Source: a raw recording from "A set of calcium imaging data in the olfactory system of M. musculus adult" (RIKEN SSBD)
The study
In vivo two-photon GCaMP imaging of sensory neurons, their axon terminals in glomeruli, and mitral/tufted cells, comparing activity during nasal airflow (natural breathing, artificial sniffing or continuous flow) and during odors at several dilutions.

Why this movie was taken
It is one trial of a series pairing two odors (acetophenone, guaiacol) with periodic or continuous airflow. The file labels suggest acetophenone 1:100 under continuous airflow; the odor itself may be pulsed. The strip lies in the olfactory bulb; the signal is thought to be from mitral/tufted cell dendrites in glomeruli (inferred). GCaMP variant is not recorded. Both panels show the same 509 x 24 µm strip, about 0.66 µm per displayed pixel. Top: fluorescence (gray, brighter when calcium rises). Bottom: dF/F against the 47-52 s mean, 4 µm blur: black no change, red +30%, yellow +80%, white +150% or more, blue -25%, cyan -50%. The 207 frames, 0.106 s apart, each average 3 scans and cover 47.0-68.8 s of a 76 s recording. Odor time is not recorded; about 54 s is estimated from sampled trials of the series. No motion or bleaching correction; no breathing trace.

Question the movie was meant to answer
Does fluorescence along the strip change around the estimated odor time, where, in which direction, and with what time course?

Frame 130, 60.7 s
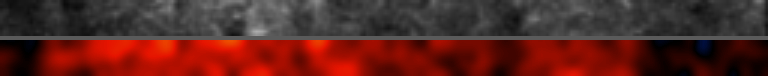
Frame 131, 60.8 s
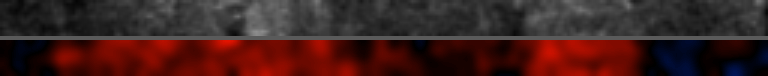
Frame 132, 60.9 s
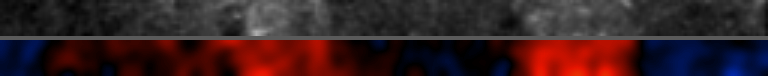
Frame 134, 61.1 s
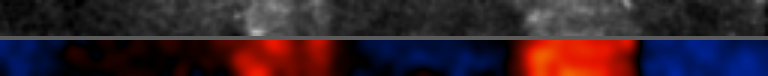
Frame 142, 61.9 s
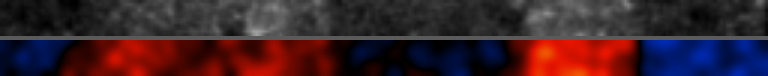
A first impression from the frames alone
The after-state is close to a negative afterimage of the odor map. Seen: within about 0.5 s of the missed beat, the two weakly driven units rise (inner group to about 33%, bright patch to about 20%), although a strongly driven glomerulus lies between them. The outer group (about -12%), the middle group (about -4%) and the dendrites beyond the narrow dark band fall below baseline. The borders are the same ones seen during the odor. Notes from sister trials say guaiacol reverses the roles: the inner group is driven hard and then falls low. Known: interneurons link glomeruli laterally, and strongly driven cells can show after-hyperpolarization. Inference: the bulb may briefly carry an inverted copy of the odor pattern, through release from lateral inhibition plus after-inhibition. That could sharpen detection of odor offset. The notes treat these after-states group by group and do not test them as one map-wide rule.

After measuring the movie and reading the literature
Not a general negative afterimage of the odor
After acetophenone stops, one weakly driven part of this mouse olfactory-bulb strip brightens and another dims below rest in all 3 trials, but the most strongly driven part stays bright, and after guaiacol the late odor pattern mostly persists, so this strip does not show a general inverted copy of the odor map.

The tests that would decide the cause (odor-free trials, other dilutions, sensory axon terminals) could not be run. The one test of the map-wide rule that could be run, during against after for six compartments in six trials, came out against it.

When the pulsed acetophenone response ends at about 60.5 s, the strip does not simply return to rest. The inner group rises from +13% late in odor to +31%, the outer group falls to -11%, the left-edge dendrites to -6% and the middle group to -4%. These levels exceed each compartment's baseline wander and keep the borders seen during odor, with no measurable sideways movement. Three-scan averaging, blur and clipping could change sizes and mix neighbours, but not create opposite signs with sharp fixed borders.

Two parts of the description fail. The bright patch is above baseline, but it was already at +20% at the end of odor and does not step up in two of three acetophenone trials. And the left group, the most strongly driven part, stays above baseline at +11%, yet was not listed.

What repeats is narrower. After acetophenone the inner group steps up in 3 of 3 trials and the outer group dips in 3 of 3; the falls of the middle group and left-edge dendrites occur in 1 of 3 each. After guaiacol the inner group is driven, then low in 3 of 3, as the notes said. But left and middle groups stay high in 3 of 3, and the outer group holds a low level it reached during odor. Of 20 driven compartment-trials, 5 fall below baseline afterwards and 14 stay above. The correlation is -0.56, -0.43 and 0.00 for acetophenone, +0.85, +0.28 and +0.20 for guaiacol; pooled +0.09, no different from shuffled labels. Late guaiacol maps predict the after-map at r = 0.80-0.99: persistence. With six compartments, single ones matter. Leaving out the left group strengthens the negative relation in acetophenone, and leaving out the outer group turns two guaiacol trials negative (-0.49, -0.62). A population tendency is therefore not excluded.

For these compartments, glomerulus- and odor-specific after-states fit best. Release from inhibition in the inner group is an inference; in one trial it climbs during odor, and the bright patch does not beat against its neighbours.

The idea is in print. PMC13066794 reports anticorrelated ON and OFF maps in mitral/tufted glomerular dendrites, calls them an inverted odor afterimage and proposes release from inhibition. What is left here is at most a one-strip counterexample for guaiacol. The source paper could not be read.

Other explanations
1. Map-wide inverted afterimage (about 10% as a rule for this strip). For: r = -0.56 and -0.43 in two acetophenone trials, E and F. Against: r = 0.00 in 131; +0.85, +0.28, +0.20 in guaiacol; within-trial r -0.32 for acetophenone (shuffle p = 0.24), +0.38 for guaiacol, +0.09 pooled (p negative 0.63). It is sensitive to single compartments: in main, leaving out B gives -0.79, leaving out E gives -0.28; in 134 and 133 leaving out F turns the sign (-0.49, -0.62), which favours a partial inversion there, while leaving out E gives +0.85 and +0.84. Six compartments cannot exclude a tendency over hundreds of glomeruli.
2. Late odor pattern persisting (sustained firing, slow clearance or indicator decay). For: guaiacol B, D and F, and acetophenone C in 129 and 130. Against as the sole account: E's step and F's dip after acetophenone. About 60% as the main component in guaiacol.
3. Inherited from sensory axons. Not testable; about 30% for some compartments.
4. Motion, focus, bleaching, display. Lateral shift 0 px in main, up to 0.8 px in sisters; opposite signs, fixed borders; under 5%.
5. Slow state change: 129 has a broad rise near 65 s, so its late levels are contaminated, but E's step at 61 s repeats.

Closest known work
Nearest opened: PMC13066794 (passages read). Two-photon imaging of mitral/tufted glomerular dendrites in Thy1-GCaMP6f mice, hundreds of glomeruli; ON and OFF vectors anticorrelated (median angle 123.8 degrees), called an inverted odor afterimage; release from inhibition and contrast enhancement proposed. Same: signal type, claim and proposed function. Differs: 5-s odors in 10-trial blocks and many glomeruli; here six compartments of one strip under artificial airflow, and last-second versus after angles of 61-87 degrees (acetophenone) and 10-31 (guaiacol), none above 90. Left as new: at most a small counterexample for guaiacol, where the late odor map persists.
PMC8474650 (opened): 438 of 500 output measurements return to baseline; minorities on-off (28), off (2), suppressed (9). Individual after-states; no map-wide inversion in the passages read.
PMC4672005 (opened): cites Patterson 2013 on olfactory afterimages; no map inversion in the passages read.
PMC11908152 (opened): excitation and suppression across mitral/tufted glomeruli; the passages read do not treat odor offset.
PMC6397952 (abstract only): M/T cells responding to concentration decrements.
PMC3578271 (abstract only): juxtaglomerular neurons coding offset.
PMC3761593, Patterson 2013 (tried, not open): title says odor representations persist as an afterimage.

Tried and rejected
During-after slope with shuffled labels: no significant negative relation. Leave-one-out: acetophenone without B -0.60 pooled; per-trial results both ways are in rivals. Late windows (8-14 s after onset): acetophenone weakens (pooled 0.00 to -0.11), guaiacol stays positive for late odor. Pixel columns: -0.60, -0.50, +0.03 acetophenone; +0.84, +0.31, +0.21 guaiacol, not independent. Lateral release beat by beat: C is not in antiphase with B or D in acetophenone (r +0.48 to +0.95), though scattered light could add in-phase signal. Step test at odor end against steps in baseline: E passes 3 of 3; C passes 1 of 3. First colour decoding misfitted blue and was replaced.

